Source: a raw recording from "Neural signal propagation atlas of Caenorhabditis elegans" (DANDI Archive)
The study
The authors activate single head neurons of C. elegans, one at a time, with a cell-sized two-photon spot while imaging calcium across the head, to ask how activity passes between neurons and how this compares with the anatomical wiring.

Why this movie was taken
It is a 59 s excerpt of one of many recordings collected to build the atlas, not chosen for what it shows. The animal is an immobilized, awake L4 larva, wild-type background (AML462), with nuclear GCaMP6s (brighter with more calcium) and the light-activated actuator GUR-3/PRDX-2 throughout its neurons. Small spots are neuronal nuclei; much larger blobs are probably not neurons. Left: fluorescence. Right: change from the first 7 s, orange up, blue down, each frame averaged with the one before. Each frame is a maximum projection of about 25 planes, 2 volumes/s, so depth is lost. Pulses: 7.5 to 8.0 s aimed at RMDVR (67% from left, 67% from top of each panel); 38.3 to 38.8 s aimed at an unidentified neuron (62%, 67%). A ring marks the aim from 3 s before each pulse, red during it. A flash only during a pulse can be artefact; motion, uncorrected, gives paired orange and blue edges. Bleaching is uncorrected; scale not recorded.

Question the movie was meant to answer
Does calcium change in the targeted neuron or in others after each pulse, and if so where, when and in which direction?

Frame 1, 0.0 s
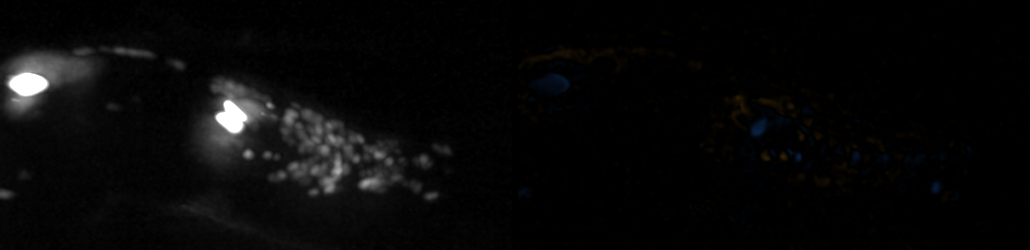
The densely packed nuclei are the head ganglia of *C. elegans*, whose neurons send processes into the nerve ring, where most of their chemical synapses and gap junctions lie. Neuropeptides can also carry signals between cells without wired contacts. Most of these neurons use graded potentials, with spikes known in a few, and depolarization opens voltage-gated calcium channels. GCaMP6s reports that calcium only after it reaches the nucleus, so fluorescence follows electrical activity with a lag.

The experiment will drive RMDVR, a cholinergic motor neuron known to act on head and neck muscles and to connect with other RMD neurons. Two-photon light should excite it through GUR-3/PRDX-2. If the drive works, calcium should rise in RMDVR, and other neurons may follow with increases, decreases or no detectable change.

No pulse has been given, so the animal is at rest but awake. Many nuclei glow moderately, which reflects indicator level as well as calcium. A few sit slightly above or below their own early average, probably spontaneous fluctuation mixed with small shifts of tissue, since some changes form adjacent opposite pairs. The saturated bodies behind the ganglia are probably non-neuronal, and their slight deficit cannot be read as inhibition.

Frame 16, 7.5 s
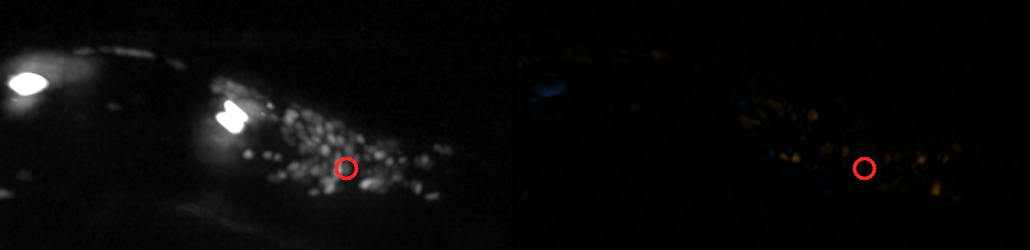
The network is still at its resting baseline, and the pulse onto RMDVR is only beginning. RMDVR's nucleus shows no clear calcium change inside the aim ring. That says little yet about whether the drive works: GUR-3/PRDX-2, probably gated through light-generated peroxide, must first depolarize the cell, and calcium must then build up in the nucleus. Averaging with the preceding frame would also dilute any immediate rise.

A nucleus near the end of the ganglia farthest from the saturated bodies goes from below its early average to above it, already brighter by 6 s. Because this rise precedes the light, it is probably spontaneous activity, though a small shift in position could contribute. Other nuclei nearby are also faintly raised now. Those beside the saturated bodies alternate between gains and losses, often in adjacent pairs, which fits tissue movement better than firing. Such fluctuations set the bar that any evoked response must exceed.

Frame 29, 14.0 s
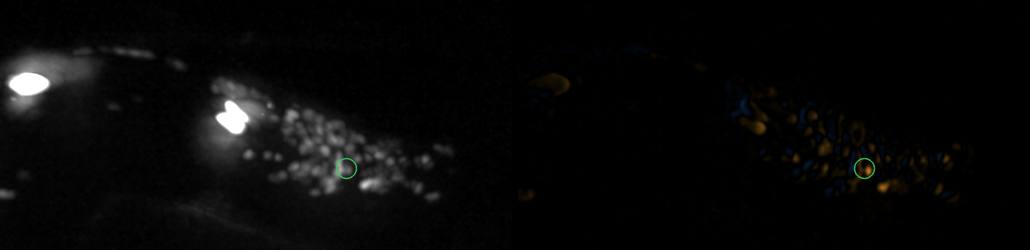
Calcium begins to rise at the targeted site only late in this interval. RMDVR's dim nucleus stays close to its early level until about 12 s, then climbs to roughly 70% above it by 14 s. A lag of 4 to 5 s is long, but slow peroxide signalling through GUR-3/PRDX-2 and nuclear accumulation could cause it, as could a spontaneous event. The faint crescent inside the ring from 8.5 s lies on a bright neighbouring nucleus at the ring's edge, so it is not RMDVR's response and may be a small shift.

A nucleus just beyond the ring, away from the saturated bodies, rises from about 9 to 11 s and is 40 to 50% brighter by 14 s. It leads RMDVR's nuclear calcium, so it need not be driven by it; spontaneous activity, shared input or transmission that outruns the nuclear signal are all possible. A smaller nucleus behind the target also starts upward at about 11.5 s.

Opposite-signed edges have multiplied too, so tissue shift contributes. No nucleus shows a convincing decrease. The nucleus active before the pulse fades, supporting a spontaneous origin.

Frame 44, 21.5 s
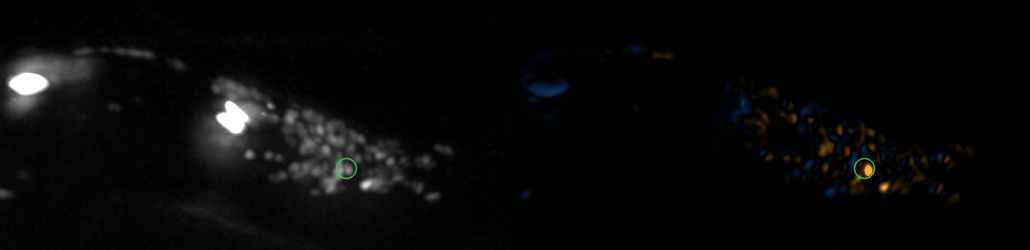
Calcium at the targeted site climbs on, in steps: about 2.4 times its early brightness at 15 to 16.5 s, over three times by 18.5 s, then a little lower through 21.5 s, more than 13 s after a half-second pulse. The change signal saturates below these values, so its apparent flat top is not a true plateau. The gain stays compact and fixed without a matching loss, so tissue shift alone is unlikely. GCaMP6s decays within seconds, so calcium is probably still being supplied, by lingering GUR-3/PRDX-2 current or a self-sustaining depolarization; RMD neurons can hold plateau potentials and a bistable resting potential [PMC6602206]. The late onset still leaves a spontaneous event or an overlapping neighbour possible.

The nucleus just beyond the ring also strengthens, to about 60% above its early level, and stays high. The nucleus behind the target and a mid-ganglion group gain roughly 45 to 60% between about 13 and 17 s. This near-coincidence could reflect a shared network event as easily as output from RMDVR.

A nucleus between the target and the mid-ganglion slips by a quarter, and one toward the saturated bodies also dims slightly; slow drift could explain both. A bright patch near those bodies at 20 s vanishes by 21.5 s, probably movement.

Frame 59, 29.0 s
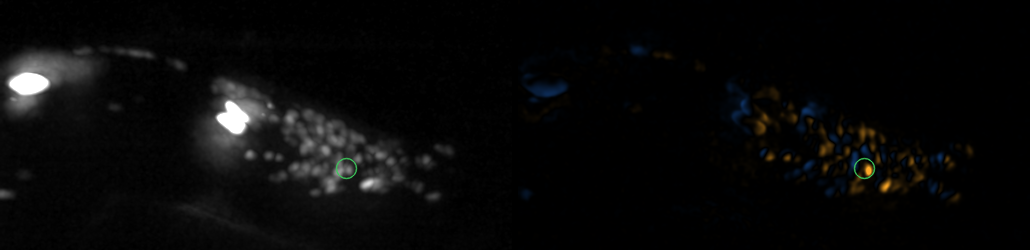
Calcium at the targeted site passes its maximum and begins to fall. RMDVR's nucleus reaches about four times its early brightness around 23 to 23.5 s, then drops to a little over twice that level by 29 s, about 21 s after the pulse ended. Clearance by pumps and exchangers is probably starting to outpace entry as the depolarization wanes. This argues against a permanently latched state, though a long-lived active state that is now ending still fits, as does a slow spontaneous event or an overlapping neighbour.

The last step up, at 22.5 s, may be partly displacement: as the hindmost saturated body changes sign, a small nucleus right beside the target jumps by about half until 26 s and then partly fades. The nucleus beyond the ring dips from 22 to 26.5 s, while the target peaks, and recovers at 27 to 29 s as the target falls. Their opposite courses weaken the idea that one simply follows the other or that both share a single input.

The mid-ganglion group stays moderately raised. Two nuclei close to the target have lost about a third of their early brightness with no equal gain beside them. The loss could be falling calcium, but it is gradual and accompanies slow tissue drift, so it is not established inhibition.

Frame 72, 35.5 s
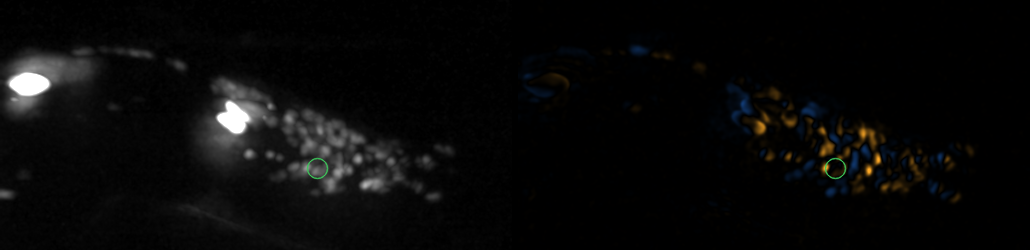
Calcium at the first target is still well above its early level at 35.5 s, about 27 s after the pulse ended. It falls unevenly: the compact gain wavers, recovers near 31.5 and 34 s, then is smaller at 35.5 s. Continued calcium entry probably offsets clearance, though tissue shift may cause some of the wavering. The nucleus just beyond that ring has lost much of its gain by 35.5 s, while the target stays raised, again separating the two.

The small nucleus beside the target brightens at 31.5 to 32 and 34.5 s but dims around 33 s, and the hindmost saturated body also flips, so movement may contribute. A pair of nuclei in the ganglion near it has climbed slowly and steadily, one to about twice its early brightness, without any step at the first pulse. Such a slow ramp looks more like ongoing network activity or gradual displacement than a response to RMDVR.

The aim has now moved to the second, unidentified neuron, not yet stimulated. Little has changed at its centre, but a nucleus at the ring's edge, already raised since about 15 s, has strengthened since about 32 s. That rise precedes the light, so later brightness there cannot simply be credited to the pulse.

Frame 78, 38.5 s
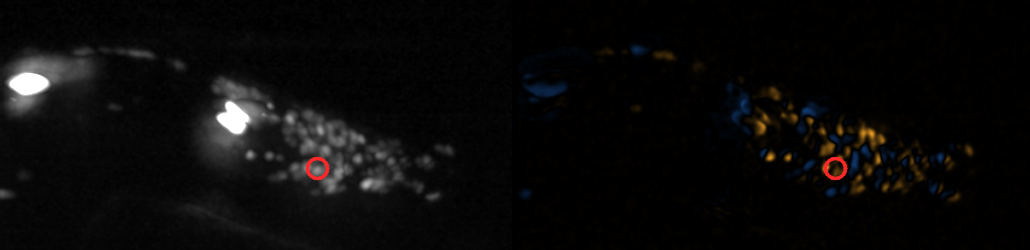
The second, unidentified neuron is just beginning to receive light, and no evoked calcium response can be claimed yet. Its centre stays near baseline through 38.0 s, then shows a slightly stronger, diffuse gain at 38.5 s. That change coincides with the pulse, so it may be stimulation light, and calcium has had little time to accumulate in the nucleus. The nucleus at the ring's edge was already raised throughout the 3 s before the light, so its calcium is probably elevated independently of this stimulus.

The first target remains above its early level, about 30 s after its own pulse, but its gain is weaker at 38.5 s than at 37.5 s. A neighbouring nucleus brightens at 37.0 to 37.5 s and then weakens too. The hindmost saturated body changes sign over the same seconds, so tissue movement probably contributes to these swings. The second pulse therefore lands on a network that has not returned to its starting state.

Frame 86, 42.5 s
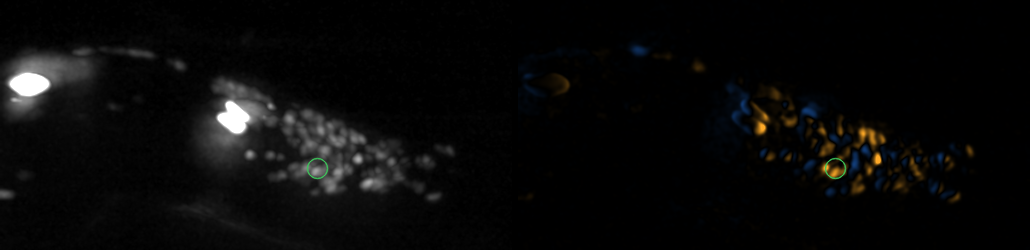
Calcium is probably rising at the second targeted neuron, sooner after its pulse and more steadily than at the first site, though RMDVR's late rise was proportionally steeper. After the light ends, a compact gain within the ring builds through successive volumes, from about a quarter above its early level at 39 s to about 80% at 42 to 42.5 s. Its persistence rules out a flash of stimulation light, and its growth fits GUR-3/PRDX-2 depolarizing the cell while calcium accumulates in the nucleus. The gain is off-centre, but by less than a nuclear radius; an overlapping neighbour remains possible. The already active nucleus at the ring's edge stays raised, so its calcium need not reflect the pulse.

The small nucleus beside RMDVR, which flickered before this pulse, brightens sharply in the single volume at 42.5 s. Tissue shifts at the same moment, as the hindmost saturated body changes sign, so this is weak evidence for a downstream response. The nucleus beyond the first ring, raised after the first pulse, is back near its early level and does not respond now. RMDVR itself has fallen to within about a third of its early level. The mid-ganglion group stays raised, much as before the pulse, and no decrease is convincing as inhibition.

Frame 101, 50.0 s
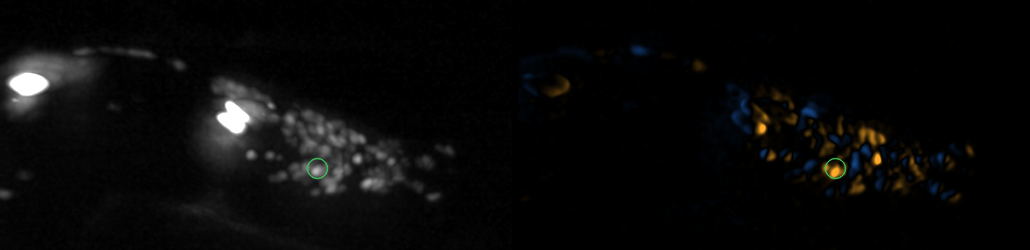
Calcium at the second targeted neuron keeps climbing, more slowly, and remains high about 11 s after its half-second pulse. The compact gain in the ring pauses around 44 to 46.5 s, then reaches slightly more than twice its early brightness by about 48.5 s and changes little through 50.0 s, when the nucleus also looks brighter in raw fluorescence. The hindmost saturated body repeatedly changes sign meanwhile, so tissue movement does not explain this sustained gain. Calcium entry probably outlasts the light, through lingering GUR-3/PRDX-2 current or prolonged depolarization, until clearance balances it. An overlapping neighbour is still possible.

The already active nucleus at the ring's edge weakens while the target strengthens, suggesting that the two do not share one calcium signal.

RMDVR has now returned to within about 10% of its early level, some 38 s after its own pulse, so its long calcium elevation was reversible. The small nucleus beside it fluctuates and drifts upward to about twice its early brightness, continuing a rise that began before the second pulse. The nucleus beyond the first ring stays at baseline, and the mid-ganglion group barely changes. None provides clear evidence of propagation. Nearby losses were present before the target's late rise and hardly deepen, so inhibition is not evident.

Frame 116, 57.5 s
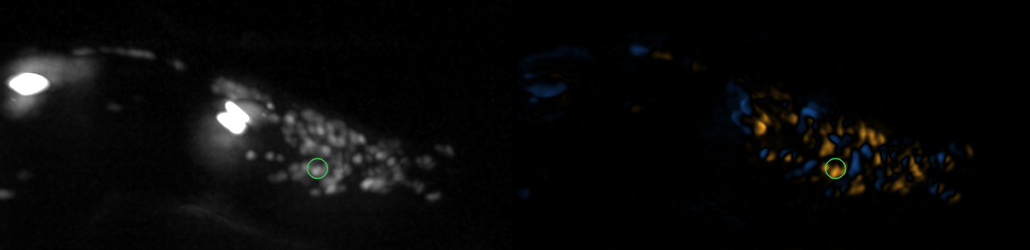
Calcium at the second targeted neuron has passed its maximum and is falling, though it is still above its early level about 19 s after the pulse ended. The nucleus stays close to its peak, about double its early brightness, until roughly 55.5 s, then drops to some 65 to 70% above it by 57.5 s. Bleaching alone is unlikely, because gains nearby persist or grow. Pumps and exchangers are probably now removing calcium faster than it enters, as GUR-3/PRDX-2 current or the depolarization wanes.

A nucleus toward the mid-ganglion gains somewhat between 54 and 57.5 s. It has been raised since about 16 s, well before this pulse, and borders a loss while the hindmost saturated body turns from gain to loss, so it is poor evidence for a late downstream response. The small nucleus beside RMDVR loses much of its gain from 53.5 s, while the target is still high, which separates their time courses.

Losses beside the target stay nearly steady, so inhibition is not shown. Both targeted sites rose after their pulses, but with one pulse each, propagation remains unproven.

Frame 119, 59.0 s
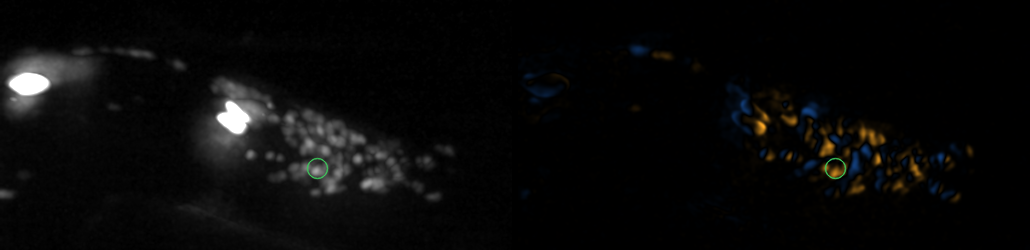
Calcium at the second targeted neuron barely changes over these last 1.5 s and stays above its early level about 20 s after the pulse. The compact gain within the ring eases slightly by 58.5 s and then holds, a difference no larger than its flicker. Clearance is therefore probably still only a little ahead of residual calcium entry, and the recording ends before the cell recovers.

The neighbour toward the mid-ganglion keeps its gain, with no new rise to suggest late propagation. The isolated nuclei behind the target still show steady pairs of gain and loss, so the tissue probably rests slightly displaced from its early position. Displacement could contribute to the neighbour's gain and the adjacent losses, but hardly explains the target's rise and slow fall.

Slow increases at both targeted sites remain the best-supported responses; neither downstream excitation nor inhibition is established from one pulse each.

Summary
Head neurons of *C. elegans* signal through synapses, gap junctions and neuropeptides. Depolarization admits calcium, which nuclear GCaMP6s reports with a lag. Light through GUR-3/PRDX-2 should depolarize the chosen cell.

Before the first pulse (7.5 to 8.0 s), some nuclei already fluctuated. At the RMDVR site, calcium stayed near its early level until about 12 s, climbed in steps to about four times that brightness at 23 s, then fell unevenly. It was still raised about 30 s after the pulse and back near its early level by about 46 s. A nucleus just beyond this site rose earlier, from about 9 to 11 s, and returned to baseline by about 42 s. Several other nuclei rose between about 11 and 17 s.

The second pulse (38.3 to 38.8 s) therefore reached a network away from its starting state. Calcium at that target built up from 39 s, roughly doubled by 48.5 s, held to about 55.5 s and then fell, staying raised at 59 s. Calcium entry probably outlasted the light at both sites until clearance overtook it. Spontaneous activity and tissue shift probably contributed to changes elsewhere.

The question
The movie answers this partly. Calcium increased at both targeted sites. The second response is better supported, because it began within a volume or two of the light after a steady baseline. The RMDVR rise was larger but began 4 to 5 s after its pulse, which leaves spontaneous activity or an overlapping neighbour possible. Elsewhere, the nucleus beyond RMDVR rose after the first pulse and could be downstream, but it led RMDVR's own nuclear calcium. A different nucleus, right beside RMDVR, brightened from 22.5 s and peaked near 50 s; its rise preceded the second pulse. A few nuclei fell gradually to about half their early brightness. The typical nucleus did not dim, so bleaching alone is unlikely, but these falls accompanied slow drift and showed no step at the second pulse, so inhibition is not established. One pulse per target cannot prove propagation.

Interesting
First, calcium at both sites far outlasted a half-second pulse, and at RMDVR it recovered. This could reflect lingering actuator current or self-sustained depolarization, as RMD bistability might allow [PMC6602206]. The persistence is fairly certain; its cause is not. Voltage recording, with and without the actuator, could separate these.

Second, the second site rose almost at once, whereas RMDVR waited 4 to 5 s and then rose more steeply. A delayed threshold event in RMDVR, different actuator levels, or a spontaneous event could explain this. I have low confidence in a cellular difference; repeated, interleaved pulses with depth-resolved identification would test it.

Third, the nucleus just beyond RMDVR rose first and dipped while RMDVR peaked. It may have its own input, respond to stray light or be spontaneously active. The mismatch is moderately certain; its cause is unknown. Identifying it, tracking motion, aiming off-target and repeating pulses in *unc-13* (synaptic release) and *unc-31* (peptide release) mutants could distinguish these.

